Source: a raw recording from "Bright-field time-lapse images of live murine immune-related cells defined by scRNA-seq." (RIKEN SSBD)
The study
The depositors filmed single live mouse cells in bright field, isolated each with an automated cell picker and profiled it by single-cell RNA sequencing, which gave its type. One set covers three cell lines (T cell, leukemia, hematopoietic progenitor); the other covers primary peripheral blood mononuclear cells (CD4+ T, CD8+ T and B cells).

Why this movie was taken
It is one of many recordings in the blood-cell set, pairing a cell's live appearance with its sequencing-defined type; it was not chosen for any event. The cell was typed as a primary CD4+ T cell. Nikon Ti2-E inverted microscope, 20x objective, one focal plane, no fluorescent marker; grey level is optical contrast and depends on focus. 30 frames, 1 min apart, 0 to 29 min. The field is a 32 x 32 µm crop, enlarged 4x to 0.08 µm per pixel, with fixed contrast and no frames dropped or averaged. The crop appears re-centred on the cell in each frame (inferred), so travel across the dish cannot be read. No treatment, stimulus or control is recorded; medium, temperature and substrate are unknown.

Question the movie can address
What do the cell's shape, outline and internal texture look like over 29 min, and do they change?

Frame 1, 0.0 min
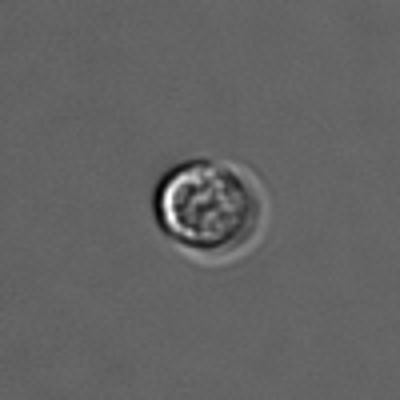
This is a primary mouse CD4+ T cell, a helper lymphocyte that circulates at rest until its receptor meets peptide on MHC class II. In resting T cells generally, a nucleus packed with heterochromatin nearly fills the cell, leaving a thin shell of cytoplasm with few mitochondria. Cortical actin and myosin under the membrane hold the cell round; when polarised, actin polymerisation pushes out a front while myosin contracts the rear. With no stimulus recorded, the movie asks whether this cell holds its form or remodels over half an hour.

At the start the cell is rounded, with no uropod or elongated axis. Its compact body is about 7 to 8 µm across, within the range of a small lymphocyte, and its coarse mottling probably combines clumped chromatin with overlying organelles, which bright field cannot separate. Along one side runs a smooth, nearly featureless crescent 1 to 2 µm wide. Its outer edge follows a circle nearly 8 µm across, as large as a lymphocyte but centred about 1.4 µm from the body, so a second round outline is probably superimposed on the cell. In two other recordings of this set such an outline strengthens as the first fades, as if two images of one cell taken moments apart were blended; here an overlapping second cell is also possible. A lamella, a broad bleb or cytoplasm beside an off-centre nucleus is less likely. One frame cannot establish activation or viability.

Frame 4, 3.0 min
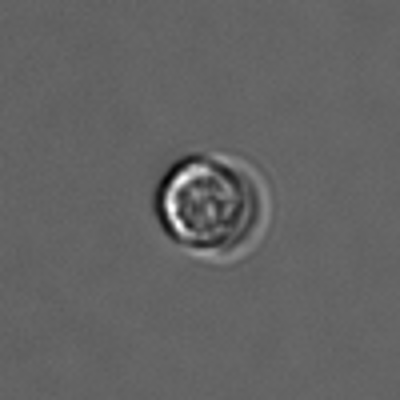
The T cell stays rounded and unpolarised, but its interior keeps rearranging: the coarse mottling differs every minute, and no patch can be followed with confidence. Moving organelles or a turning nucleus could do this, but so could passive rolling, since thermal motion alone would turn an unattached cell this size by tens of degrees per minute. Small focus changes, and the overlap of two outlines, may add to it, so the shifting texture does not prove active transport.

The body edge bulges into a blunt corner at 2 min and is rounder again by 3 min, too brief to count as lasting remodelling. The crescent stays on the same side without ruffling or steady swelling, which weakens the case for an active lamella or a growing bleb and suits a second outline displaced from the body. By 3 min the gap has widened to a little over 2 µm and an extra arc separates body from crescent. It lies about 0.6 µm outside the body's dark rim, where lone lymphocytes in this set have their optical fringe, so it is probably the body's own fringe uncovered as the two outlines separate, rather than the edge of a nucleus.

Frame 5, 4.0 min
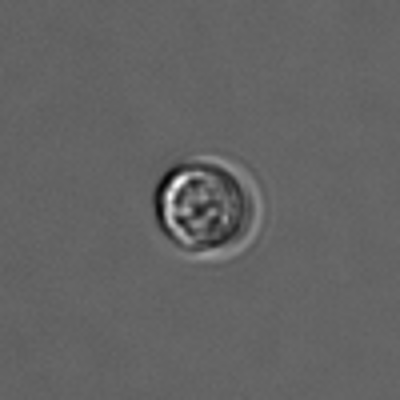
The T cell keeps its round, unpolarised form, and the second contour it showed at 3 min does not last. The extra arc is gone, and the flanking crescent has narrowed from a little over 2 to about 1.4 µm around a body of nearly unchanged width. The two outlines have probably moved closer by about half a micrometre, so that the body's fringe merges with the crescent; a stable nuclear boundary would not vanish this way. In other blebbing cells a bleb is pulled back over 1 to 2 min as its new cortex contracts [PMC4632591], so timing alone cannot exclude that, but nothing here requires it.

The mottling has again regrouped, now into coarser patches, yet the strong rim and the crescent keep their sides. If the whole cell is rolling, fixed features should turn with it, so both are probably at least partly optical; otherwise the contents are moving inside a stationary outline.

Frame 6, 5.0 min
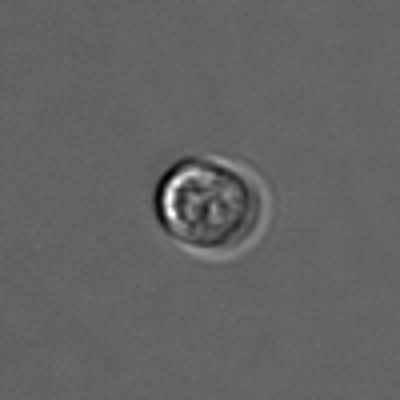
The T cell loses some of its roundness this minute but does not polarise. Its body lengthens by only about 0.4 µm toward the crescent, its flanks flatten, and a blunt corner stands out at one end of the strong rim, much like the one at 2 min. Local changes in actomyosin tension could flatten and bulge the cortex this way, but so could a slightly non-spherical cell turning to show another profile. No ruffle or protrusion extends from the corner.

The crescent widens again by a few tenths of a micrometre, and a faint inner line returns in the gap at the same distance outside the body, about 0.6 µm. This undoes the narrowing at 4 min, so that change is better read as fluctuation than as a completed bleb retraction. Two overlapping outlines drifting together and apart would fit this back-and-forth. The mottling has regrouped again and is softer, which suggests the contents or the focal level shifted without showing which.

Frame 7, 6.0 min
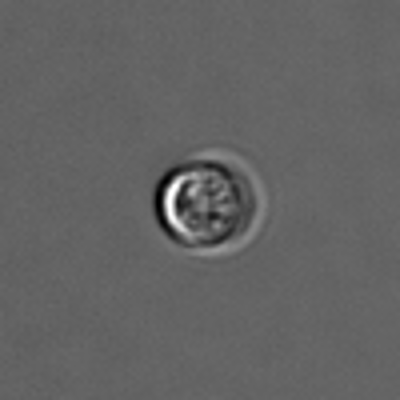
The T cell rounds up again without polarising: the blunt corner is gone, the flattened flanks curve outward, and the body shortens by about half a micrometre toward the crescent, so it is now nearly circular. This makes the 5-min elongation another brief fluctuation. Cortical tension from actin and myosin would restore a round outline this way, but a slightly oblong cell turning end-on would look similar.

The crescent, still smooth and 1 to 2 µm wide, swings about 20 to 25° around the body, and the strong rim opposite follows by about 20°. Fixed uneven illumination alone would not turn this axis. A second outline shifting by a few tenths of a micrometre relative to the body would, and it would also change where the two edges reinforce each other, so the swing is not good evidence that the cell itself turned. The dark edge facing the crescent becomes fainter and broken, and the mottling finer, which suggests a different level is now in focus.

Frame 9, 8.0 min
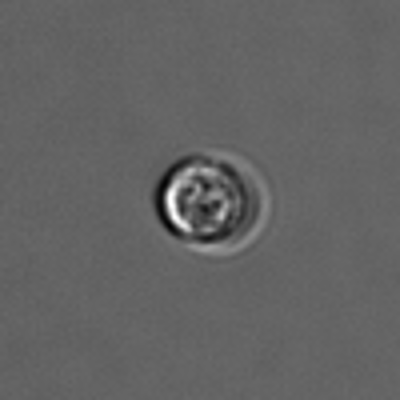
The T cell stays round and unpolarised, with changes in its diameter of only a few tenths of a micrometre. Its crescent narrows by about half a micrometre at 7 min and is back near its earlier width by 8 min, repeating the earlier fluctuations. It remains smooth, without ruffles or a lasting bulge, so there is still no sign of spreading or of a leading edge.

By 8 min the mottling, fine at 7 min, has become coarse, the dark rim has thickened, and a nearly complete inner ring borders the contents. A resting lymphocyte's nucleus lying just beneath a thin cytoplasmic shell could produce this ring, but a vertical shift of the cell or focus would coarsen all three together and is the simpler explanation. A small notch also breaks the rim at one end of the crescent. It may be a shallow fold in the cortex or merely overlapping fringes; whether it persists should help decide.

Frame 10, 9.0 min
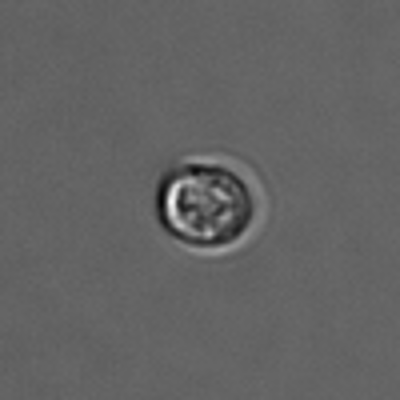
The T cell deforms more clearly this minute, from nearly circular to a blunt oval, without forming a uropod or leading edge. Its body lengthens by about 0.3 µm toward the crescent and narrows by about half a micrometre across it, with one flank flattened. Uneven cortical actomyosin tension could squeeze a fairly constant volume this way, but a slightly flattened cell rolling to a new profile could too. The body has been oval and recovered before, so this counts as remodelling only if it lasts.

The crescent thins to about 1 µm where the body extends into it and reaches further around the flattened flank. Its outer edge moves inward only slightly, so most of the thinning comes from the body's change rather than a retracting margin.

The nearly complete inner ring is gone, weakening its reading as a nuclear boundary. A step now interrupts the rim at the crescent's end, well around from the 8-min notch; it may be a shifted fold, but following the crescent's end also fits overlapping fringes.

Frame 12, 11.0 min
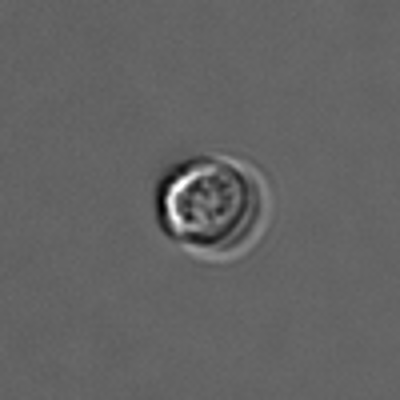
The T cell recovers from its 9-min oval within a minute, then becomes slightly angular by 11 min, still with no uropod or leading edge. That makes the oval another passing deformation. By 11 min a blunt corner marks the strong rim and the flank facing the crescent is flattened, which uneven cortical tension or a turn to another profile could produce.

The crescent changes more. Still about 1.4 µm wide at 10 min, it reaches roughly 2 µm by 11 min as its outer edge moves outward by about half a micrometre, and it covers less of the body's circumference. A smooth bleb could swell this fast, but a second outline sliding further from the body fits better, because a second arc again fills the gap about 0.6 µm outside the body's rim, as at 3 min. An arc that keeps this distance and shows only when the gap is wide is probably the body's own fringe rather than a fold.

The step now sits at the crescent's other end, so a fixed fold is less likely than two outlines crossing. The mottling has regrouped again.

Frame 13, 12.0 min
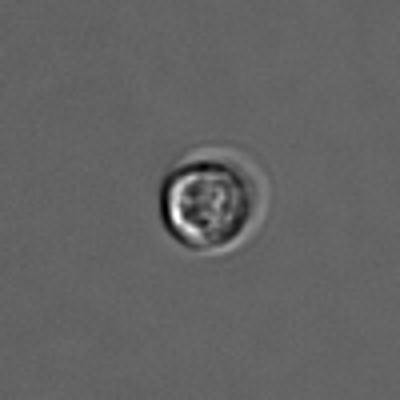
The T cell stays unpolarised while the second outline shifts around it. The widest part of the crescent swings roughly 50° around the body, and the strong rim opposite follows in the same direction by about half as much. The crescent narrows on the flank it leaves to the 0.7 to 0.8 µm of an ordinary edge fringe and reaches about 1.7 µm on the flank it enters. Fixed uneven illumination cannot explain a swing this large.

A cell turning rigidly in the plane of view would carry both features equally, so this is weak evidence for rolling. A displacement of one outline relative to the other by several tenths of a micrometre is enough, whether they are two images of this cell or two overlapping cells. A bleb travelling around the cortex, as seen in some other cells, is possible, but the crescent keeps its smooth circular edge and nothing swells.

The body again becomes almost circular, and loses its corner, step and second arc, so none marks a lasting fold. The mottling changes too much to show whether the cell turned.

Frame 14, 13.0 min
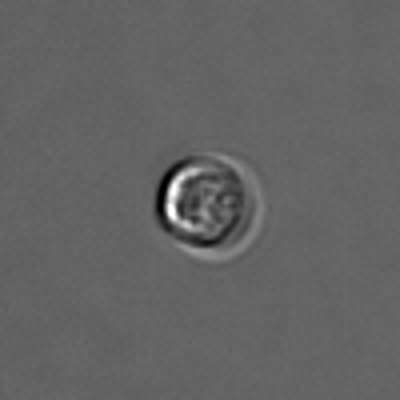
The T cell does not polarise, and the 12-min shift of its second outline is largely undone. The crescent's widest part returns around the body by roughly 50°, narrowing on the flank it had just entered and reopening to about 1.8 µm on the one it had left. The whole profile hardly changes in length, so nothing has swollen. A reversal this soon suits small random displacement between two outlines better than a bleb travelling steadily around the cortex.

The strong rim turns in the same sense but much less, about 15°. Again a rigid turn of the cell in the plane of view would carry both equally, so rolling is not shown.

The body becomes angular again, with a flattened flank and blunt corner facing the widest gap, where a faint second arc reappears at its usual 0.6 µm from the body. The arc fits the body's fringe being uncovered. Cortical tension could reshape the flank, but crossing fringes could also make it look flat.

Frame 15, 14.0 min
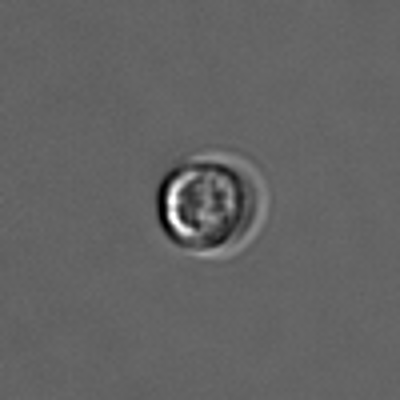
The T cell stays unpolarised while its second outline settles to a new position over a profile of nearly constant size. The crescent's widest part swings roughly 20 to 30° back around the body. It reaches nearly 2 µm close to opposite the strong rim, with about 0.8 µm on each side. That side width is what an ordinary edge fringe gives around lone lymphocytes in this set, so the extra micrometre or so measures how far the second outline is displaced. A smooth margin or a broad, lasting bleb would not need to narrow to exactly this fringe on both flanks; neither attachment nor viability can be judged.

The blunt corner softens and the body becomes nearly circular, although the gap stays wide and retains a faint second arc. The arc therefore goes with the gap and not with the corner. The edge facing the crescent is now dark and continuous and the mottling is coarser, so a focus change probably contributes.

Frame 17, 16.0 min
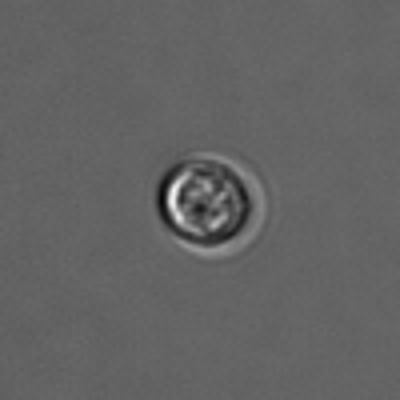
The T cell remains unpolarised while its body outline broadens within one minute, then largely holds for the next. By 15 min the body reaches about half a micrometre further toward the crescent, and the gap there narrows from about 1.9 to 1.2 or 1.3 µm. The whole profile shortens by only 0.1 to 0.2 µm, so retraction of a bleb would explain little of this. Relaxing cortical tension could let the body broaden, and a slightly oblong body could turn to a longer profile. The two outlines also move closer, which can shift the body's apparent edge on that side, so not all of the broadening need be real.

The second arc disappears as the gap narrows, as expected if it is the body's fringe merging with the crescent. By 16 min the body has a small point facing the crescent, with a faint kink in the margin nearby. These could be a local cortical bulge or overlapping outlines, but nothing extends from them. The rim and mottling soften at 15 min and sharpen into coarse patches at 16 min, which suggests that focal level contributes and leaves organelle movement unproven.

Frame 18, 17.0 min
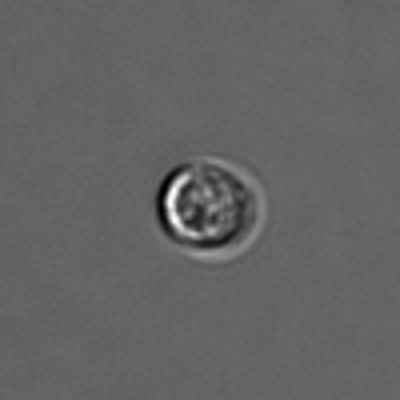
The T cell stays rounded and unpolarised, and its outline partly reverses the 15-min broadening. The gap opposite the strong rim grows from about 1.3 to 1.7 µm, yet the whole profile keeps its size to about 0.1 µm, so nothing has swollen; the body outline and the second outline have drawn slightly apart.

The small point and margin kink seen at 16 min are gone, replaced by an uneven, fainter edge with a grey inner band. They were therefore not the start of a protrusion.

A narrow break now cuts the body's rim where the strong rim meets one end of the crescent, and a pale streak runs inward from it by 1 to 2 µm. A cortical fold or cleft could do this. However, this is where the second outline crosses the body's edge, and the 8-min notch also lay at a crescent end and did not last, so the pale ring of one outline cancelling the dark rim of the other is the better reading. The mottling regroups again, without showing whether organelles moved.

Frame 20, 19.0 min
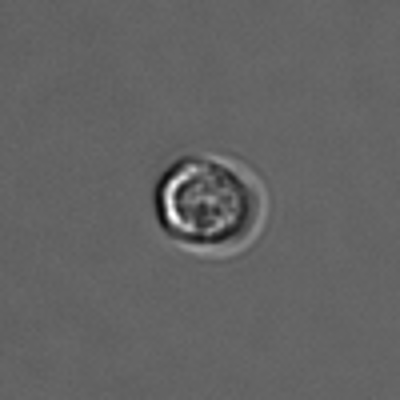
The T cell holds its round, unpolarised form through 18 min, then becomes angular by 19 min without extending a leading edge or uropod. Its body changes diameter by only a few tenths of a micrometre, but the strong-rim side straightens into short facets with blunt corners. Uneven actomyosin tension could flatten patches of cortex this way, though a slightly irregular cell turning would also change its profile. Earlier corners were lost within minutes, so this is not yet lasting remodelling.

The rim break is smaller at 18 min and closed by 19 min, and its inward streak is gone, so it was not a deepening cleft. The crescent still ends nearby, so crossing outlines alone need not produce a break; focus must matter too. The thicker, more even dark rim at 19 min favours some focus change.

The gap changes little overall: it stays near 1.7 to 1.9 µm at 18 min and is about 1.5 µm at 19 min, while the whole profile lengthens by only about 0.2 µm. The second outline is therefore holding its side and distance while the body's own edge changes.

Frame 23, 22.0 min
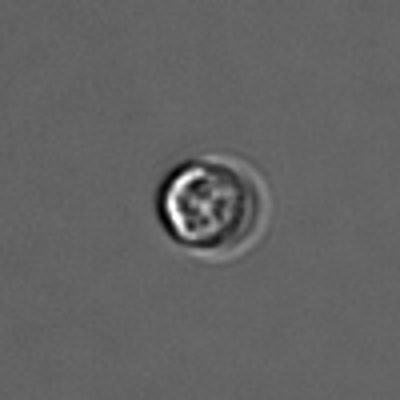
The T cell rounds up again without polarising, so the facets seen at 19 min were another passing shape. They persist at 20 min and soften by 21 min, leaving a small corner where the strong rim meets the crescent. By 22 min that corner is gone too, leaving one slightly flattened side. Relaxing cortical tension could restore the curve, as could a slightly irregular body turning; nothing grows from either facet or corner.

The crescent's widest part swings by about 15° around the body at 21 min and returns by 22 min, when the gap opposite the strong rim reaches about 2 µm. The whole profile changes by only a few tenths of a micrometre, again favouring displacement of a second outline over swelling. A second arc returns clearly in this wide gap about 0.7 µm from the body's rim, where the body's own fringe should lie.

The inner rim highlight shortens at 20 min, then becomes long and intense as the mottling coarsens. Focus, or the way the two outlines overlap, could explain the texture change without organelle transport.

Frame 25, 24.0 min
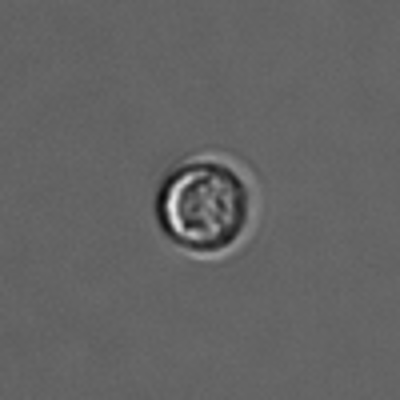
The T cell becomes rounder and more nearly concentric with its second outline, still without polarising. At 23 min its body widens by about 0.3 to 0.4 µm into the gap, ending in a small blunt point. By 24 min the point and the flattened side are gone, leaving an almost circular body.

The gap opposite the strong rim narrows from about 2 to 1.5 µm, then to about 1.2 or 1.3 µm, with most of the loss in the first minute. The centres of the two outlines, over a micrometre apart at 22 min, now lie only about 0.2 µm apart, and the whole profile shortens by roughly 0.8 µm along that axis while its width across hardly changes. Two equal-sized outlines sliding into register would shorten the profile in just this way, with no loss of cell material; partial bleb retraction would not be expected to leave an almost even ring.

The second arc vanishes as the gap narrows, as at 15 min. The rim highlight dims and the mottling becomes finer, so a focus change probably contributes, and organelle movement remains unproven.

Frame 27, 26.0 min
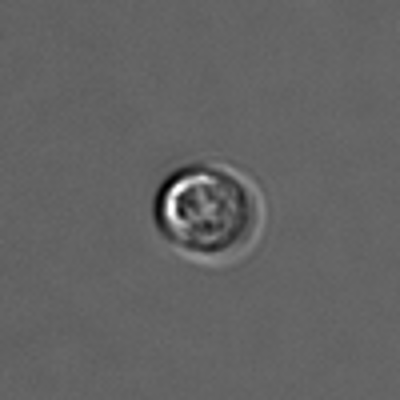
The T cell's two outlines separate again within a minute and then shift slightly around each other, still with no leading edge or uropod. By 25 min the gap opposite the strong rim reopens by roughly 0.4 µm as the outer edge moves out. This quick return makes the 24-min profile better explained by the outlines briefly coming into register than by a completed bleb retraction.

By 26 min the crescent's widest part swings about 15° around the body, thinning on the flank it leaves, and the strong rim turns in the same sense by a similar amount. A small turn of the whole cell could do this, but so could a shift of the second outline by a few tenths of a micrometre, and neither needs active contraction.

The body becomes slightly oval, with one flattened flank and a step where the crescent meets the strong rim. Uneven cortical tension or a new profile could make the oval; the step lies where the outlines cross. The mottling regroups again, so it cannot show whether the cell turned.

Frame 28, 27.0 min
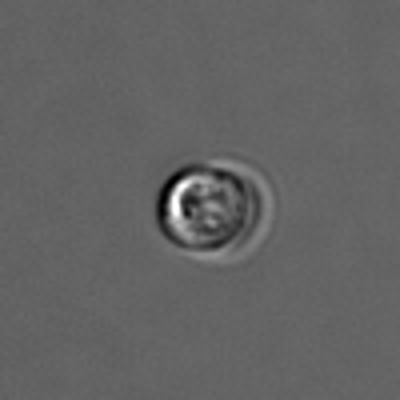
The T cell's second outline swings back toward its earlier position, with no sign of polarity, which makes the 26-min shift another reversal within a minute. The crescent's widest part returns by roughly 10 to 15°, and the rim highlight shifts the same way by slightly less. Moves this small do not distinguish a cell rocking in place from two outlines sliding over each other.

The gap opposite the strong rim widens from about 1.5 to 2 µm or slightly more. The whole profile lengthens by only 0.1 to 0.3 µm, so part of the widening comes from the body's near edge drawing back. Two outlines moving apart would do this, reversing the 24-min overlap; a smooth bleb expanding briefly is possible but less likely, since a clear second arc returns in the gap about 0.6 µm from the body, as it has whenever the gap was wide enough to uncover the body's fringe.

The body is again nearly circular and the step is gone, so neither was lasting remodelling.

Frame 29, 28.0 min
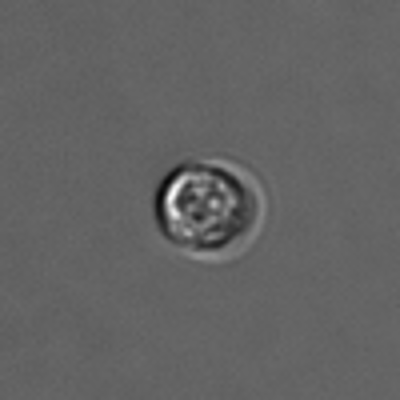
The T cell's outlines draw closer again, undoing much of the 27-min separation without polarising. The gap opposite the strong rim narrows from about 2.1 to 1.8 µm, mainly because the outer edge draws in. The whole profile shortens by about 0.3 µm while its width across hardly changes, as at 24 min but to a smaller degree. Such repeated, reversible shortening favours two round outlines sliding over each other, though partial bleb retraction is still possible. The second arc nearly disappears as the gap narrows, as before.

The body edge facing the gap becomes blurred and slightly pointed, and a step reappears where the strong rim meets one end of the crescent. Overlapping outlines could produce both; a small cortical bulge could blur the edge too, but nothing extends into the gap.

The mottling breaks into smaller, sharper spots, one near the centre bright with a dark surround. This could be an organelle or chromatin clump newly in focus, so it does not show transport.

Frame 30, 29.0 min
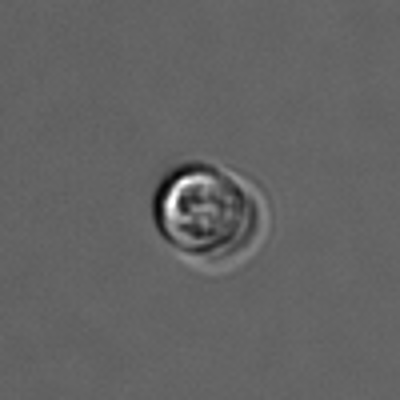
The T cell ends the recording rounded and unpolarised as its second outline slides out again. The widest part of the crescent turns roughly 15° around the body and the strong rim follows by a similar amount. The gap grows from about 1.8 to 2.2 µm, and the profile lengthens by 0.3 to 0.5 µm. The second outline's centre is now about 1.6 µm from the body's. The crescent's sides also look straighter, making it more cap-like, but a lens-shaped overlap of two outlines explains this more simply than a broad bleb or thin lamella extending slightly.

The second arc returns about 0.6 µm from the body as the gap widens. The step, blurred point and bright central spot disappear, so none lasted, and the coarser mottling still cannot show organelle transport.

Over 29 min the cell's shape fluctuates from minute to minute but always recovers, and it forms no lasting leading edge or uropod. Some other cells in this set push out clear projections during the same half hour, so one of that size would have been seen here. This fits an unstimulated lymphocyte with slight cortical flexing or passive movement, but does not establish resting state or viability. Whether the second outline is another image of this cell or another cell stays open.

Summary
A CD4+ T cell patrols at rest until its receptor meets peptide on MHC class II. In resting T cells generally, a large nucleus nearly fills the cell and cortical actomyosin keeps it round; polarised cells push out an actin-driven front and contract the rear. This cell stays rounded throughout, with a body of about 7 to 8 µm beside a smooth crescent up to about 2 µm wide.

It deforms briefly and recovers: it becomes oval at 9 min and is round again by 10 min, and its facets at 19 to 20 min are gone by 22 min. Uneven cortical tension or turning of an irregular cell could do this. The crescent is probably not a part of the cell's body. Its edge follows a lymphocyte-sized circle, and it behaves as a second round outline superimposed on the first, displaced by about 0.2 to 1.6 µm. It shifts by about 50° at 12 min and back at 13 min, and by smaller steps of about 15° at 26 to 29 min. The outlines come nearly into register at 24 min and separate again by 27 min. The mottling regroups almost every minute, but no organelle can be tracked. No lasting uropod or leading edge forms.

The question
The movie answers this partly. The cell's general form is clear: rounded and coarsely mottled, as at 0, 8, 14, 22 and 29 min. Its outline does change, but reversibly: the 9-min oval and the corners at 2, 5, 11 and 19 min do not last. Its texture also changes, from fine at 7 min to coarse at 8 min, for example.

The causes are not resolved. One focal plane cannot separate rolling, focus shift, cortical tension and organelle movement, and overlap with the second outline also alters the body's apparent edge and texture. Breaks, steps and notches where the outlines cross should not be read as membrane folds. Other cells in this set push out obvious projections within the same time, so the absence of one here is informative. Without a control or marker, roundness alone does not establish resting state or viability, and re-centring hides migration.

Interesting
1. The second outline always lies toward the same side. In two other recordings of this set, a second outline, displaced toward that same side, strengthens as the first fades. That is what blending two images of one moving cell, taken moments apart where camera fields overlap, would give. Adding together two single-cell images from this set with a 1 to 2 µm shift reproduces the crescent. I am fairly confident of the overlap but less sure of its source: a second cell lying above or below would look similar, and would matter more, because the sequenced material might then come from two cells. The unstitched fields or a z-stack would decide.

2. A second arc appears in wide gaps (such as 3, 11, 13 to 14, 22, 27 and 29 min) and disappears when they narrow. It stays about 0.6 to 0.7 µm outside the body's rim, where the body's own optical fringe should lie, and the same arc appears in the added images. It is therefore probably that fringe, not a membrane fold or nuclear edge.

3. The mottling reorganises within a minute. Organelle or nuclear movement is possible but uncertain. Faster three-dimensional imaging with DNA and mitochondrial dyes, compared with fixed cells and cells treated with cytoskeletal inhibitors, could separate active movement from rolling.

